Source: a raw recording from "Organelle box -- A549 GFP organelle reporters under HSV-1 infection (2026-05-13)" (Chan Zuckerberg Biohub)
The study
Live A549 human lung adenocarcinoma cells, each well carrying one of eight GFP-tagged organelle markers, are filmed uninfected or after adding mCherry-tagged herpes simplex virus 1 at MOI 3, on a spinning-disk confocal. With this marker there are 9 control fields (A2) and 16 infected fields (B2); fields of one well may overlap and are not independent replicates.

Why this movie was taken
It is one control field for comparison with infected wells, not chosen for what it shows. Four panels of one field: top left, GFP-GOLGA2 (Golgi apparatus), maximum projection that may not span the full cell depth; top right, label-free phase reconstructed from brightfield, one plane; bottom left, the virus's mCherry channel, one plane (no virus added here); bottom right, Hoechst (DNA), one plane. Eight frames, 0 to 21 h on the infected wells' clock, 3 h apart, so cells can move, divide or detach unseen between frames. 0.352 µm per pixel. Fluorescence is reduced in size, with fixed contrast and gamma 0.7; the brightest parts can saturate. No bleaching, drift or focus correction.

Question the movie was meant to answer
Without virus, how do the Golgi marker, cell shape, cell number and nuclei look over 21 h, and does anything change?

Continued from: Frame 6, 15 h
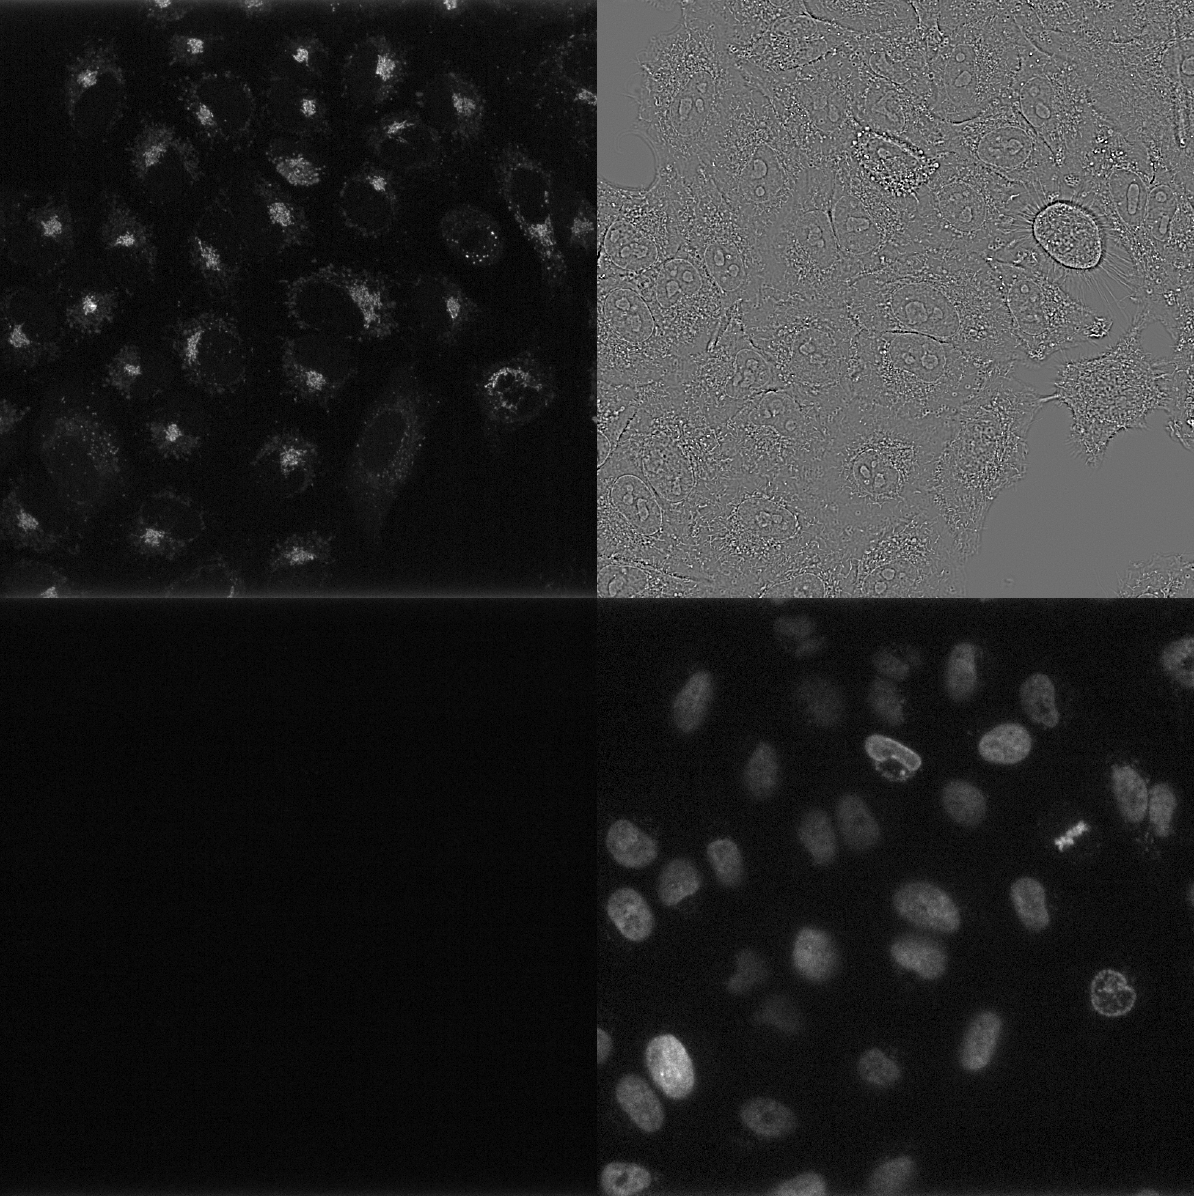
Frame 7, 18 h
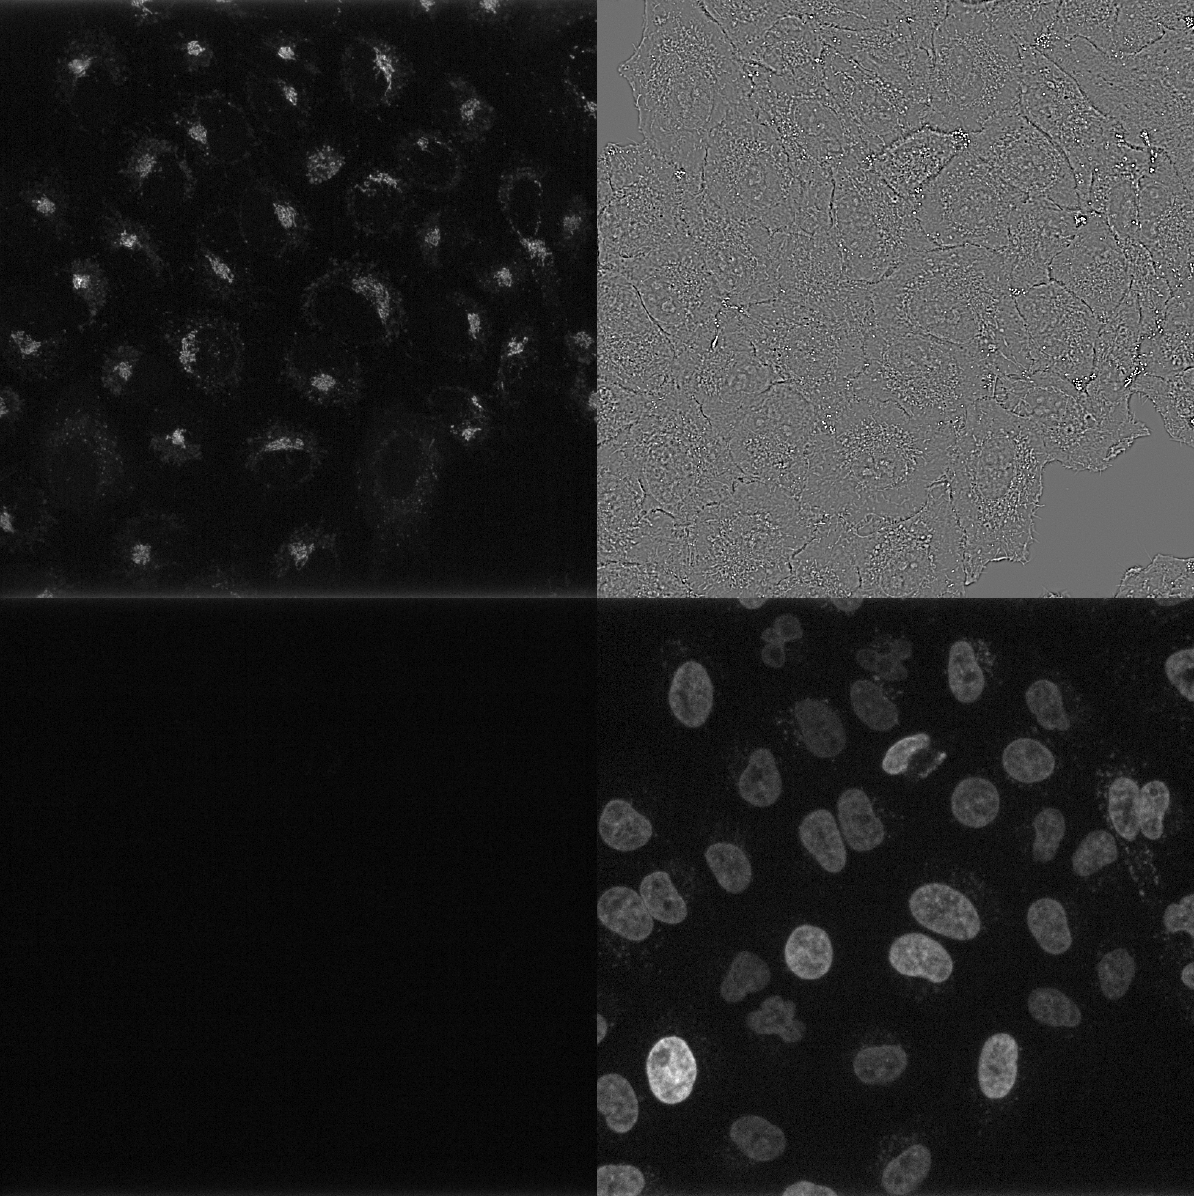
Both cells caught at 15 h have completed division, confirming that the broad edge cell was in prophase, not dying. The metaphase plate has been replaced by two small, smooth nuclei, and the clumped nucleus by another pair. Each of the four probable daughters already has its own GOLGA2, compact or as a short ribbon in three and as two neighbouring pieces in one. So mitotic Golgi dispersal here largely reversed within 3 h, presumably as CDK1 activity fell, GM130 was dephosphorylated and dynein regathered the membranes. The daughters have also flattened and rejoined their neighbours, closing much of the gap the edge cell had opened.

The two dim nuclei near the top, where a division probably occurred before 12 h, remain strongly lobed. In the lower-left pair, one daughter has smoothed while the other, an oval at 12 h, has become strongly lobed. So at least that lobing arose after the envelope had re-formed, and folding by cytoskeletal pull is as plausible as uneven segregation or faulty envelope reassembly. Their Golgi are clustered.

The crescent-nucleus cell is flatter and persists with a rounded GOLGA2 cluster, again weakening the case for death. Hoechst puncta now accompany many healthy nuclei, supporting dye-laden lysosomes, although sharper focus helps reveal them. mCherry remains dark.

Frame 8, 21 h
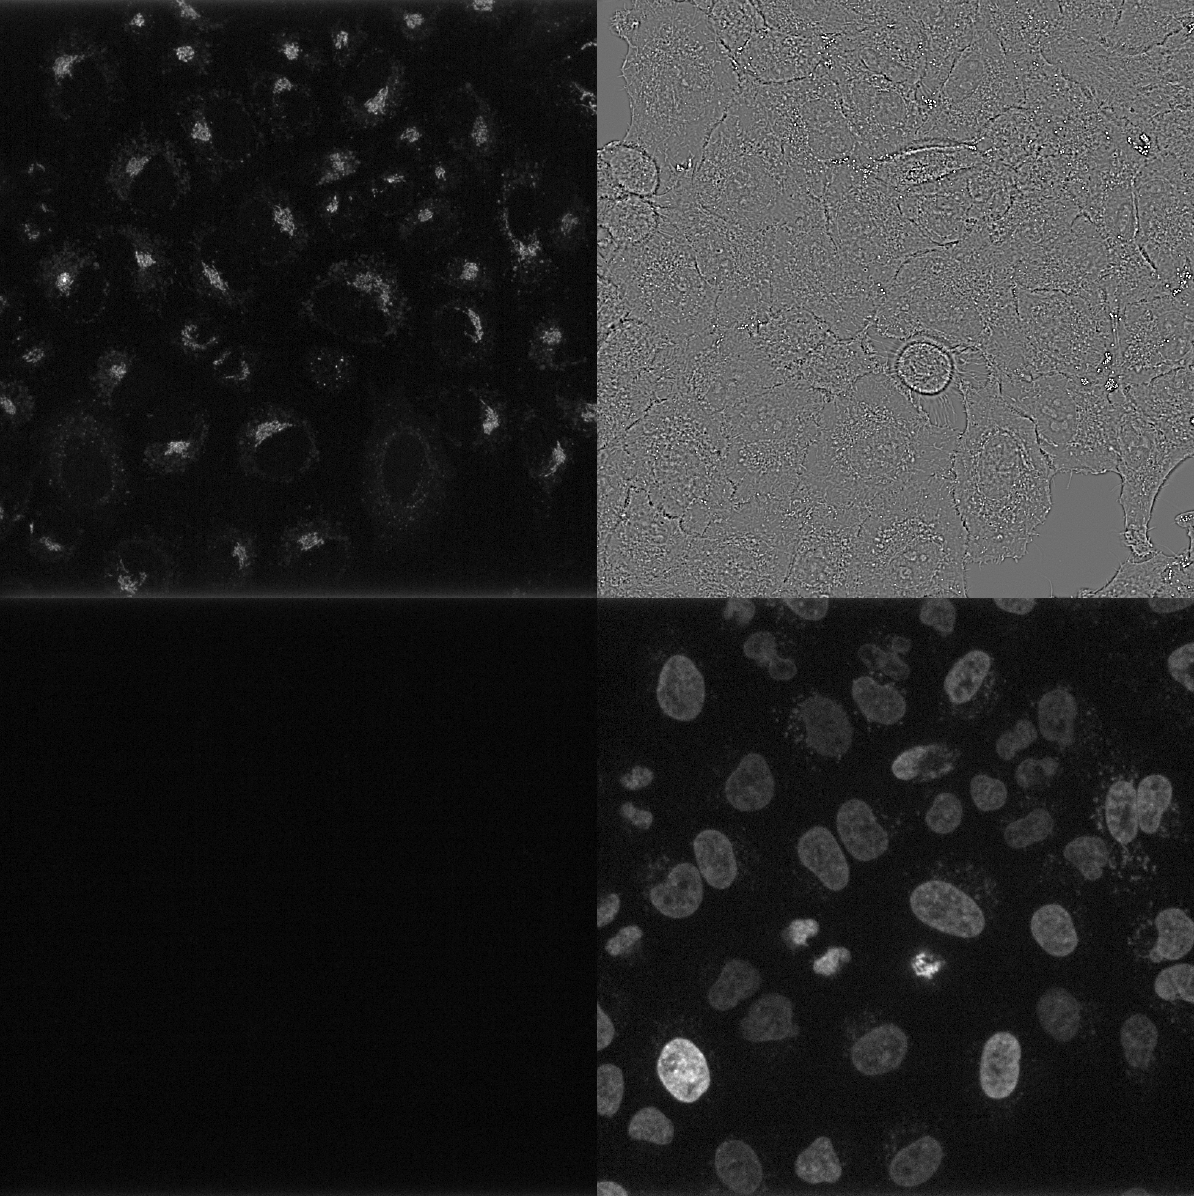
Division now dominates this uninfected island: about five cells finished dividing within these 3 h and one is in mitosis, and side by side they show the Golgi cycle in stages. The cell beneath the large central one has rounded on retraction fibres. Its condensed chromosomes, probably in prometaphase, are not aligned, and its GOLGA2 is haze with a few puncta. At the left edge, two still-rounded daughters with small, uneven nuclei hold only GOLGA2 fragments. Left of centre, a slightly flatter pair with still-compact chromatin already has curved GOLGA2 strips, so the Golgi regathers before chromatin fully relaxes. Right of centre, two round nuclei have probably become four small ones, each with a GOLGA2 patch; another pair at the left border probably divided too.

The strongly lobed lower-left nucleus has filled out, so its folding was reversible, although the upper two remain lobed. The crescent-nucleus cell persists, elongated between neighbours. Spreading keeps shrinking the bare substrate, from roughly a third of the field at the start to well under a tenth.

Nuclei have risen from about 33 to about 52. The divisions seen account for roughly half of the rise; the rest lie near the borders and probably moved in. Interphase Golgi stay juxtanuclear, except in the two weak expressers, and most dispersal tracks mitosis. mCherry remains dark.

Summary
These A549 cells live as a cohesive sheet: they spread by lamellae at free edges, pull on shared junctions, and round up to divide. GOLGA2 reports a Golgi that is probably held beside the nucleus by microtubules and dynein and dismantled when cells enter mitosis. From 0 to 9 h the sheet rearranged and closed gaps with no visible division. Golgi stayed mostly juxtanuclear while moving around nuclei and shifting between compact and extended forms. By 12 h two divisions had probably finished unseen, one in a cell whose ribbon had opened into threads at 9 h. At 15 h a metaphase cell held only GOLGA2 haze and puncta, and the broad edge cell, with clumped chromatin, had a fragmented Golgi. By 18 h both had left paired daughters with mostly gathered Golgi, so dispersal largely reversed within 3 h. At 21 h about five more divisions had finished, and a probable prometaphase cell, rounded daughters with fragments, and flatter daughters with curved strips showed successive stages. CDK1 and Plk1 probably drive this cycle, but neither was measured.

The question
The movie answers this clearly for this field and only partly for uninfected cells in general. Interphase Golgi remain clustered beside the nucleus throughout (0, 6, 12 and 21 h), with wide cell-to-cell variation and two weak expressers that show only haze or scattered puncta. No lasting breakdown spreads through the population. Dispersal accompanies mitosis (15 and 21 h), so infected cells with scattered GOLGA2 need a check for condensed chromosomes. In one infected field used for comparison, by 12 to 15 h GOLGA2 is scattered puncta in most cells, few of them mitotic, which this control never shows. Cells spread until bare substrate falls from roughly a third of the field to well under a tenth, and nuclei rise from about 33 to about 52 by division and by movement into the field. Most nuclei stay intact and enlarge; mean Hoechst signal per nucleus falls by about a third between the sharp 6 and 18 h frames, so dimming alone is not an infection effect. No death is evident. mCherry remains dark. Three-hour gaps, focus changes and one field limit rates and counts.

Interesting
1. One weak-GOLGA2 cell has the brightest interphase nucleus in nearly every frame, with about twice the in-plane Hoechst signal of nuclei about to divide. The other weak expresser is bright but overlaps normal expressers at first. Both keep roughly 90% or more of their total signal from 0 to 21 h while many other undivided nuclei dim, and neither visibly divides. Polyploidy, G2 arrest or poor dye efflux could explain this; confidence is low with two cells and one optical plane. DNA-content cytometry, endogenous GM130 staining and efflux inhibition would separate these.

2. Divisions cluster late: none through 9 h, two by 12 h, two more by 18 h, then about five plus one under way at 21 h. With a doubling time near a day, roughly nine would be expected among 33 cells by 9 h. A lag of the whole well is unlikely, because other control fields of this well hold mitotic cells between 0 and 6 h. Many nuclei here begin small and paired and then enlarge, so this island may have been filmed just after a local burst of related divisions; I am moderately sure it is local. Lineage counts across all nine fields and a FUCCI reporter would test it.

3. Nuclear lobing is common but not fixed. The upper daughters first seen at 12 h stay lobed to 21 h, yet a lower-left daughter goes from oval at 12 h to strongly lobed at 18 h and fills out by 21 h. That favours reversible folding by cytoskeletal pull in that cell, while missegregation or faulty envelope reassembly remains possible in the upper pair; confidence is low. Histone and lamin reporters imaged every few minutes, with and without Hoechst, would test this.

